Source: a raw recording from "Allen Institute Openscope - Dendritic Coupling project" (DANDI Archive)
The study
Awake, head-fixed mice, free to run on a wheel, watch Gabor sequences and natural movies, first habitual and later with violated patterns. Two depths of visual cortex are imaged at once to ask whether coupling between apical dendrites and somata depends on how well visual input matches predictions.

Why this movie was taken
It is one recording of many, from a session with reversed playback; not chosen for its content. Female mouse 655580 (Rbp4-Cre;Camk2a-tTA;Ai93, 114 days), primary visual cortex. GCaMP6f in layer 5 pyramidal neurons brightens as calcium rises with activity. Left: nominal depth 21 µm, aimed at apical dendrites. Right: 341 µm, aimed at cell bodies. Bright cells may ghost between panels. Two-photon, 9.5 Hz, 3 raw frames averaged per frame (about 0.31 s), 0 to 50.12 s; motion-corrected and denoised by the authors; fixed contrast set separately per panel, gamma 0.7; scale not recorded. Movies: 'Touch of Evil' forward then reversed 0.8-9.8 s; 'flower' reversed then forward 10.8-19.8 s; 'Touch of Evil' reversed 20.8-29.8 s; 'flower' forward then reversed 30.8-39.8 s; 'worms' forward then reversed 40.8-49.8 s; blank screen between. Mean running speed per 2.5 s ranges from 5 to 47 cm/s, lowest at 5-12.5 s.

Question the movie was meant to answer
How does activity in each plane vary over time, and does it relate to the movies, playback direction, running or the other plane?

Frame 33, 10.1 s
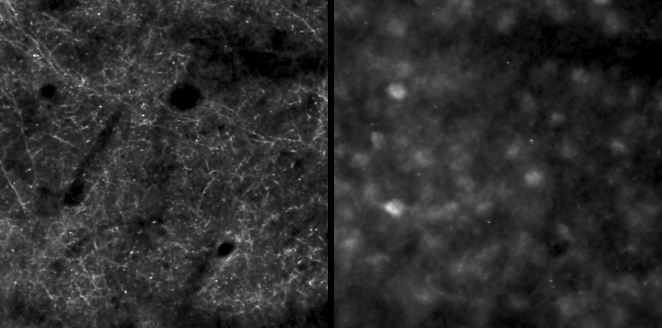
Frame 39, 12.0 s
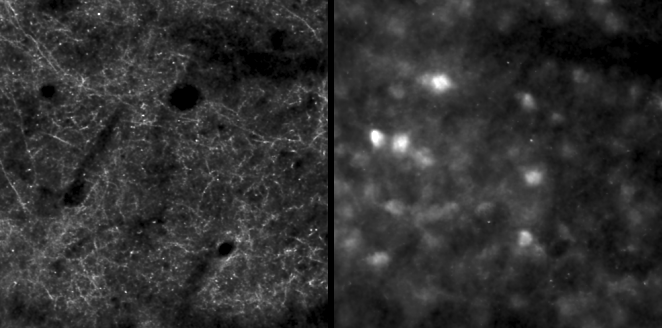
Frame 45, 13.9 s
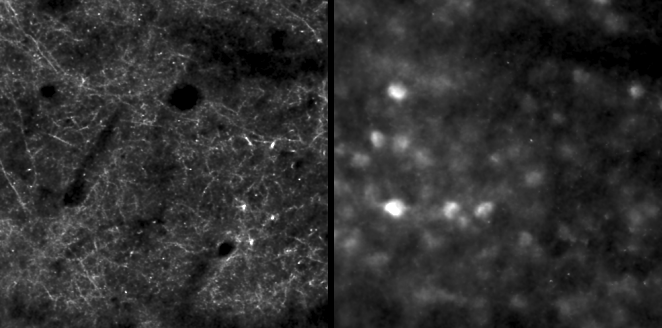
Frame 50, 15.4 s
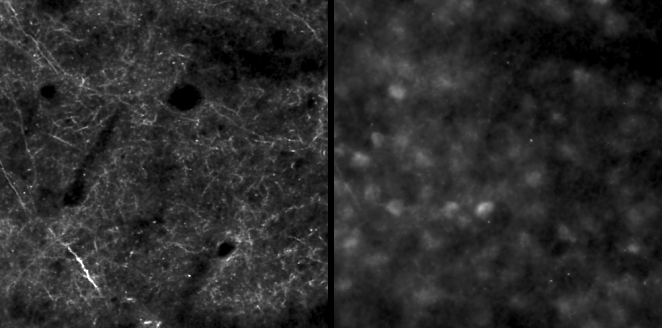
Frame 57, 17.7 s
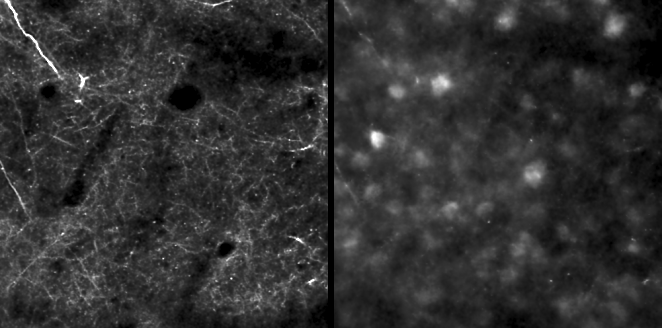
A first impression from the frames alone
Same somatic site is active without its branch before about 20 s, but with it in every noted event after 29 s. Frames: a soma at this site is bright or moderately bright at 9.8-10.1, 12.0-12.6, 17.7 and 19.9 s, and the small-vessel branch is dark each time. From 29.3 s the site flares with that branch at 29.6, 35.0-35.3, 38.1, 39.1 and 45.1 s. The notes listed only the 20.2 s exception, so the split looks ordered in time rather than random. Inference: one neuron's soma-tuft coupling may have switched from weak to strong within a minute, which is what the study is looking for. Alternatively, two overlapping neurons were sampled in turn as the tissue shifted axially. The more wedge-shaped early profile favours the second reading.

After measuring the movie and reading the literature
One bright spot, probably two overlapping neurons
A spot in the cell-body layer lights up four times without its dendrite before 21 seconds and five times with it after 29 seconds, but the one large unaccompanied flash has a different shape and may well come from another cell, so a change of coupling within one neuron is not shown.

What could not be tested comes first: there was no depth record, no raw undenoised data and no whole session, so the identity of the cell behind each event is inferred from shape. The check of shapes at other sites also came out partly against my reading.

In layer 5 neurons, a calcium rise in the cell body may or may not be accompanied by one in the tuft near the brain surface. The reader saw one somatic site flare without a tuft branch before about 20 s and with it after 29 s, and asked whether coupling had switched on.

The split is real: the branch is at noise level in 4 of 4 early somatic peaks and rises 26-37 noise units in 5 of 5 late ones. The pairing looks genuine: in the late half this site is the best match in the deep plane, and eight days earlier a matching set of branch pieces appears once, when this site stands out most.

The early events are not one kind. The 17.5 s event is a dim donut displaced upward; 9.7 s is too weak to assign. The 20.0 s event, the only unaccompanied one of full size, is a wedge whose band-passed footprint correlates 0.75-0.81 with the others, which correlate 0.90-0.95 among themselves. A second overlapping neuron is the likeliest reading. The 11.9 s event has the late footprint but about half the size, and two other pairs lose their branch at their smallest event. Francioni and colleagues reported this in mouse V1: at least 40% of somatic events, mostly small, fade before the tuft.

Against this, unfiltered footprints overlap, factorisation separates no second cell, none is resolved in two other sessions, and 5 of 6 comparison sites matched worst near 18-21 s. Slight tissue deformation at that time is therefore possible, although masked structure in both planes looks ordinary at 20 s and the late cell was in plane at 11.9 s.

Processing could matter. Three-frame averaging and denoising blur outlines; denoising also leaks events about 3 s backwards, which explains a slow branch brightening from 26 s. It would hardly hide transients this strong. The clip is 480 of 37,455 raw frames, and the pattern was chosen after looking, so its order in time may be an excerpt effect.

None of 14 pairs in the four other movies shows a full-size unaccompanied event, though selection favours coupled pairs. No paper on this dataset was found. The finding is most likely ordinary: overlap plus known attenuation of weak events, in one site only.

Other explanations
1. Same neuron, axial shift or local deformation near 20 s, changing its outline and perhaps taking the branch out of focus (about 18%). For: deep-plane images decorrelate a little around 17-25 s; other sites' footprints also differ near 18-21 s; the 20 s block is slightly less like late than early frames (deep 0.769 against 0.795, tuft 0.881 against 0.898). Against: with active pixels masked, its mean similarity is typical (tuft 0.889, range 0.878-0.898; deep 0.781, range 0.761-0.798); 10-frame mean lateral shifts are at most 0.2 px; nearby tuft ridges stay bright; 11.9 s already has the late footprint. No positive control shows these tests would see a few micrometres.
2. One neuron switching from weak to strong soma-tuft coupling (about 12%). For: strict order, all or none, full size at 20.0 s. Against: that event's shape; without it and the donut only two small unaccompanied events remain (9.7, 11.9 s).
3. Branch not belonging to this soma (about 6%). Against: 5 of 5 late coincidences; best match of the deep plane (r 0.92 in the late half); coincidence again 8 days earlier (1 event). Coincidence is not anatomical proof.
4. Crosstalk or denoising creating the split (about 4%). Against: branch and site lie roughly 105-220 px apart, and a ghost falls at the same spot; the denoiser leak is a few per cent of the peak. Raw frames were not available.

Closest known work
Nearest: PMC6974354 (opened; Francioni 2019): layer 5 neurons of awake mouse V1, soma, trunk and tuft imaged semi-simultaneously. At least 40% of somatic transients fade before the tuft, mainly small ones; almost all tuft events appear in the soma; visual stimulation and running do not change coupling. Same: every branch event has a soma event, and small soma events lack the branch. Different: dense labelling, unproven cell identity. Left as new: only the unproven possibility that a full-size event failed.
PMC8815790 (opened): false transients at a neuron's site from neighbours, recognised by mismatched spatial profiles. Same: the reasoning applied to 20.0 s. Different: a general method, no soma-tuft pairs.
PMC10860604 (opened): same group and question, earlier dataset, compartments not from the same neurons.
PMC4951199 (opened): two-photon mesoscope with about 4 µm axial resolution; notes that poorer axial resolution may conflate neurons. Not necessarily the microscope used here.
PMC10192216 (opened for passages): descriptor of the earlier dataset.
PMC7318612 (not opened; abstract): axial motion artefacts in behaving mice.

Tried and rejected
Local factorisation with 2-4 components: no clean cell split. Footprint comparison allowing blur: 20.0 s falls only near the lower quartile of the null, so the stronger claim depends on band-passing. Tighter-core comparison at six other sites: meant as a null, but 5 of 6 had their poorest match near 18-21 s; partly spoilt by baselines and neighbours, and counted as evidence against my reading. The resting rise of the branch from 26 s was first read as focus change, then attributed to denoiser leak. Tuft partner for 20.0 s: only specks of amplitude 0.12-0.21. First session registration failed on a software argument, redone in a check. Searches for the denoising method found no matching paper, so its identity and its window of about 30 raw frames each side are inference. In a check the branch pixels of the other session were chosen at its 31.6 s event, so that z is circular; the transferred mask (z 19.6) and template match are not.

